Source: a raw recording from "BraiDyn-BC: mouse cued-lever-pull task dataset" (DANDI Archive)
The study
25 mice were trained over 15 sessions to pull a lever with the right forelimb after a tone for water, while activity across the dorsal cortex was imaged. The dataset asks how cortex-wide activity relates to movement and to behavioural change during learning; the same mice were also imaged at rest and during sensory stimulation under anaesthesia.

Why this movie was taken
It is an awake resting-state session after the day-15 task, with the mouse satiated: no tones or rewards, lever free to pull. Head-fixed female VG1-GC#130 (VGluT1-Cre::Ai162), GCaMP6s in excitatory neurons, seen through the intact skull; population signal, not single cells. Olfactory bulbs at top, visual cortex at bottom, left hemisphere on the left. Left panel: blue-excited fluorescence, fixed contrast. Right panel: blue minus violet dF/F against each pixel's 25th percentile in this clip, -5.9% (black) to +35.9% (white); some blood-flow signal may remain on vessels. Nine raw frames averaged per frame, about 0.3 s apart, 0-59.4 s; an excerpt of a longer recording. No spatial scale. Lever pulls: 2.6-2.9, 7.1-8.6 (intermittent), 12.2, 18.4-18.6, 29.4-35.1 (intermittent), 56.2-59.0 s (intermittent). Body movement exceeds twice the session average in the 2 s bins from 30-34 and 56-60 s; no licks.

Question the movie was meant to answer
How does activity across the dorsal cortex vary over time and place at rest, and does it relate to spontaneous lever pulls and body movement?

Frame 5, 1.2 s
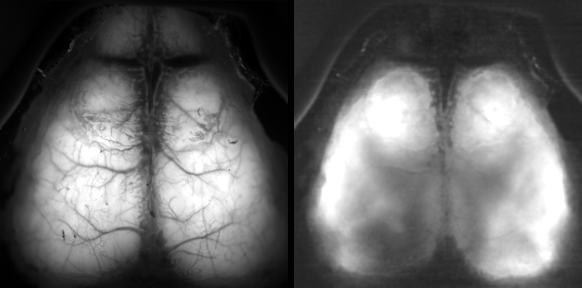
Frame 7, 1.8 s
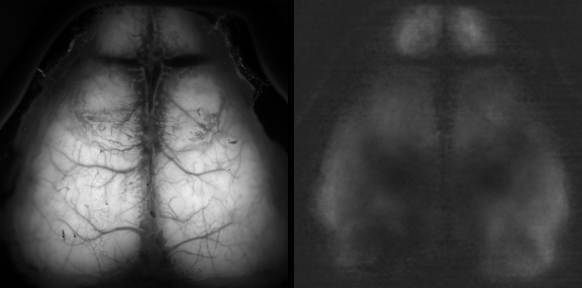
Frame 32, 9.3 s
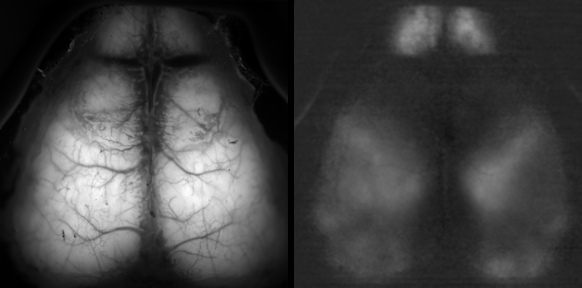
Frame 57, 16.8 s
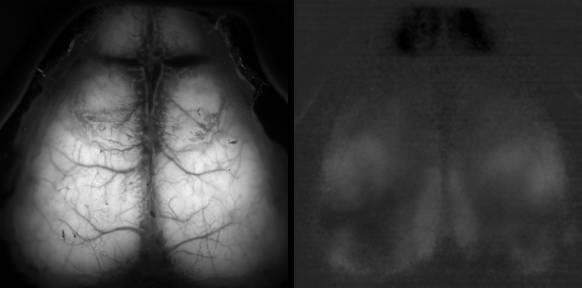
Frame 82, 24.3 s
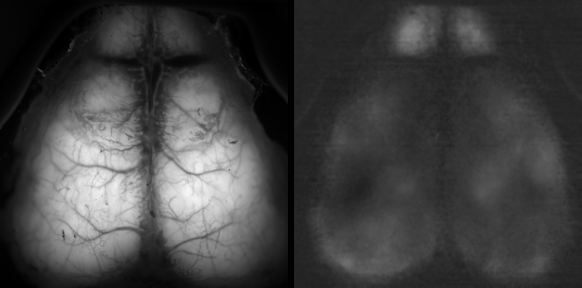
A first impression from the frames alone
Sub-second bilateral bursts whose regional map changes each time. Seen: abrupt bilateral surges at 1.2, 4.8, 6.0, 43.2, 48.3 and 52.2 s, several rising within one 0.3 s step and largely gone 0.3-0.6 s later. No pull occurs at these peaks. Maps differ: 1.2 s favours frontal, lateral and right visual cortex, 4.8 s spares posterior visual cortex, 43.2 s peaks in posterolateral visual cortex, and 52.2 s includes almost everything. Known: some GCaMP6 transgenic lines show brief interictal-like events. Inference: a stereotyped epileptiform focus would be expected to repeat one map, so the varying maps leave room for a shared trigger filtered by each area's momentary excitability, or for physiological down-to-up transitions.

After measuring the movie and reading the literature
Recurring interictal-like cortical flashes in one imaged mouse
In all three clips opened from one mouse, in a dataset described as free of abnormal brain flashes, brief, large, two-sided bursts of cortical activity appear about six times a minute, and 14 of 18 have a close match in shape on another day instead of changing every time.

What is untested comes first: there is no LFP, no separate violet channel and no 33 ms data, so whether these bursts are abnormal, and where they start, is inferred.

The mouse sits still, and its dorsal cortex repeatedly flashes on both sides. The mean corrected signal jumps from about -2% to 21% within one 0.3 s frame at 1.2 s and is back within 0.9 s; 52.2 s is similar and 43.2 s slightly slower. Six bursts meet the criterion in 59 s: five of the reader's six plus 10.5 s. None has a pull beside it. Shift, olfactory bulbs, blue-only panel and the small implied reference change argue against artefact. Averaging nine raw frames can blunt a peak but not invent it; one-minute excerpts leave session rates unknown.

The claim that the map changes each time does not hold. Bursts at 4.8, 6.0 and 10.5 s share one frontolateral map (r 0.90-0.97); those at 43.2 and 52.2 s share a broad one weighted to posterolateral visual cortex (r 0.81). Across three clips of this mouse, 14 of 18 bursts find a match of r >=0.8 on another day, against 9 of 31 other peaks (frames). The maps form a small, partly graded repertoire.

Tall narrow peaks, the published sign of aberrant activity in GCaMP6 mice, occur in 3 of 3 clips of #130 and, smaller, in #78, with essentially none in #52 or #109. The gap from broad peaks is clear in the rest clip but not in the two task clips. Steinmetz and colleagues (PMC5604087) describe events of this size, rate, symmetry and anterolateral bias, mostly in Emx1-Cre;Ai93 mice and usually sparing visual cortex. What remains new is a candidate case in VGluT1-Cre::Ai162 with several recurring maps. I hold interictal-like activity at about 65%; physiological bursts are the main rival.

Two measurements go against the simple reading. In the task clips 7 of 12 bursts lie within 0.3 s of a pull onset (1.8 expected), though wider windows lose the effect. And pre-burst state is weakly related to each burst's map (p = 0.003 within session), which favours the reader's excitability idea, although leftover signal biases that test.

The source paper states that its animals showed no aberrant short-duration, large-amplitude activity, citing Fig. S2a,b, which could not be opened. The deciding test is prominence-width analysis of the raw 33 ms frames for all 25 mice, then LFP in this genotype.

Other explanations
1. Physiological synchronous bursts in quiet wakefulness (down-to-up transitions, micro-arousals), about 25%. For: still animal at rest, varied maps, intermediate events in #78, no clean width gap in two clips of #130. Against: near-absence in #52, which has a long still period after 31 s, and in #109; the height and brevity. Not separable without LFP.

2. Shared trigger filtered by each area's momentary excitability (the reader's idea), a mechanism compatible with either account; about 30% that it matters. For: pre-burst state matches its own burst map better than shuffled ones within session (-0.17 against -0.29, p = 0.003; p = 0.046 across sessions). Against: all these correlations are negative on average, and the peak frame still contains leftover pre-burst signal, which biases the test in its favour; near-identical maps recur over weeks, which a few fixed routes explain more simply.

3. One fixed focus with one map: <5%. Frontolateral and posterior maps correlate only 0.10-0.35. Several foci or routes remain possible.

4. Motion, illumination, splice, reference-channel or averaging artefact: <2%. See artefact checks. Averaging can lower or widen a peak but cannot create it.

5. Ordinary lever movement: <5% for the rest clip (0 of 6 near a pull, low load-sensor values); open for the task bursts.

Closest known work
Nearest: PMC5604087 (opened, passages plus a long section), Steinmetz 2017. Same: bilateral, brief, >10% dF/F, >0.1 Hz, narrow-tall branch in prominence-width, anterolateral predominance, no obvious behavioural signs. It includes 1 of 5 Slc17a7-Cre;Camk2a-tTA;Ai93 mice and a GCaMP6s Ai94 mouse. Differs: Ai162 is not in its incidence table; visual cortex is usually spared; events are called stereotyped within a recording; LFP confirmed them. Left as new: such candidates in VGluT1-Cre::Ai162, with several recurring maps.

PMC5550430 (opened, passages), Rossi 2017. Same: brief interictal events in awake widefield calcium imaging. Differs: drug-induced single focus in V1.

PMC7835516 (abstract only). Same: bursts that look global but start at shifting local foci. Differs: isoflurane burst suppression in rats.

PMC12307678, the source paper (opened, passages), reports no such events.

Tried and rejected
- Map 'different every time': rejected.
- Clean two-cluster split of maps: not established. Frontal bursts are coherent (median r 0.74), the posterior-dominated group chosen by a cutoff is not (0.36), and the anterior-posterior balance is graded. The near-global bursts at 43.2 and 52.2 s, day-1 41.1 s and day-8 49.2 s do agree (r 0.66-0.89).
- My first control for recurrence (random frame differences, median 0.45) was too easy. Against other real peaks the difference is smaller but remains.
- Burst-pull coincidence: in single clips with the -0.3 to +0.6 s window p = 1.0 (rest), 0.053, 0.12, and 0.052 for #78. Two task clips pooled: p = 0.002 to 0.04 in five windows, but 0.39 for +-1 s and 0.55 for -0.6 to 0 s; 0.084 with rest added at -0.3 to +0.6 s. Windows were chosen after looking.
- Onset area and spread: not measurable at 0.3 s.
- Searches for published reports of epileptiform events in Ai162 cortex returned no direct report.

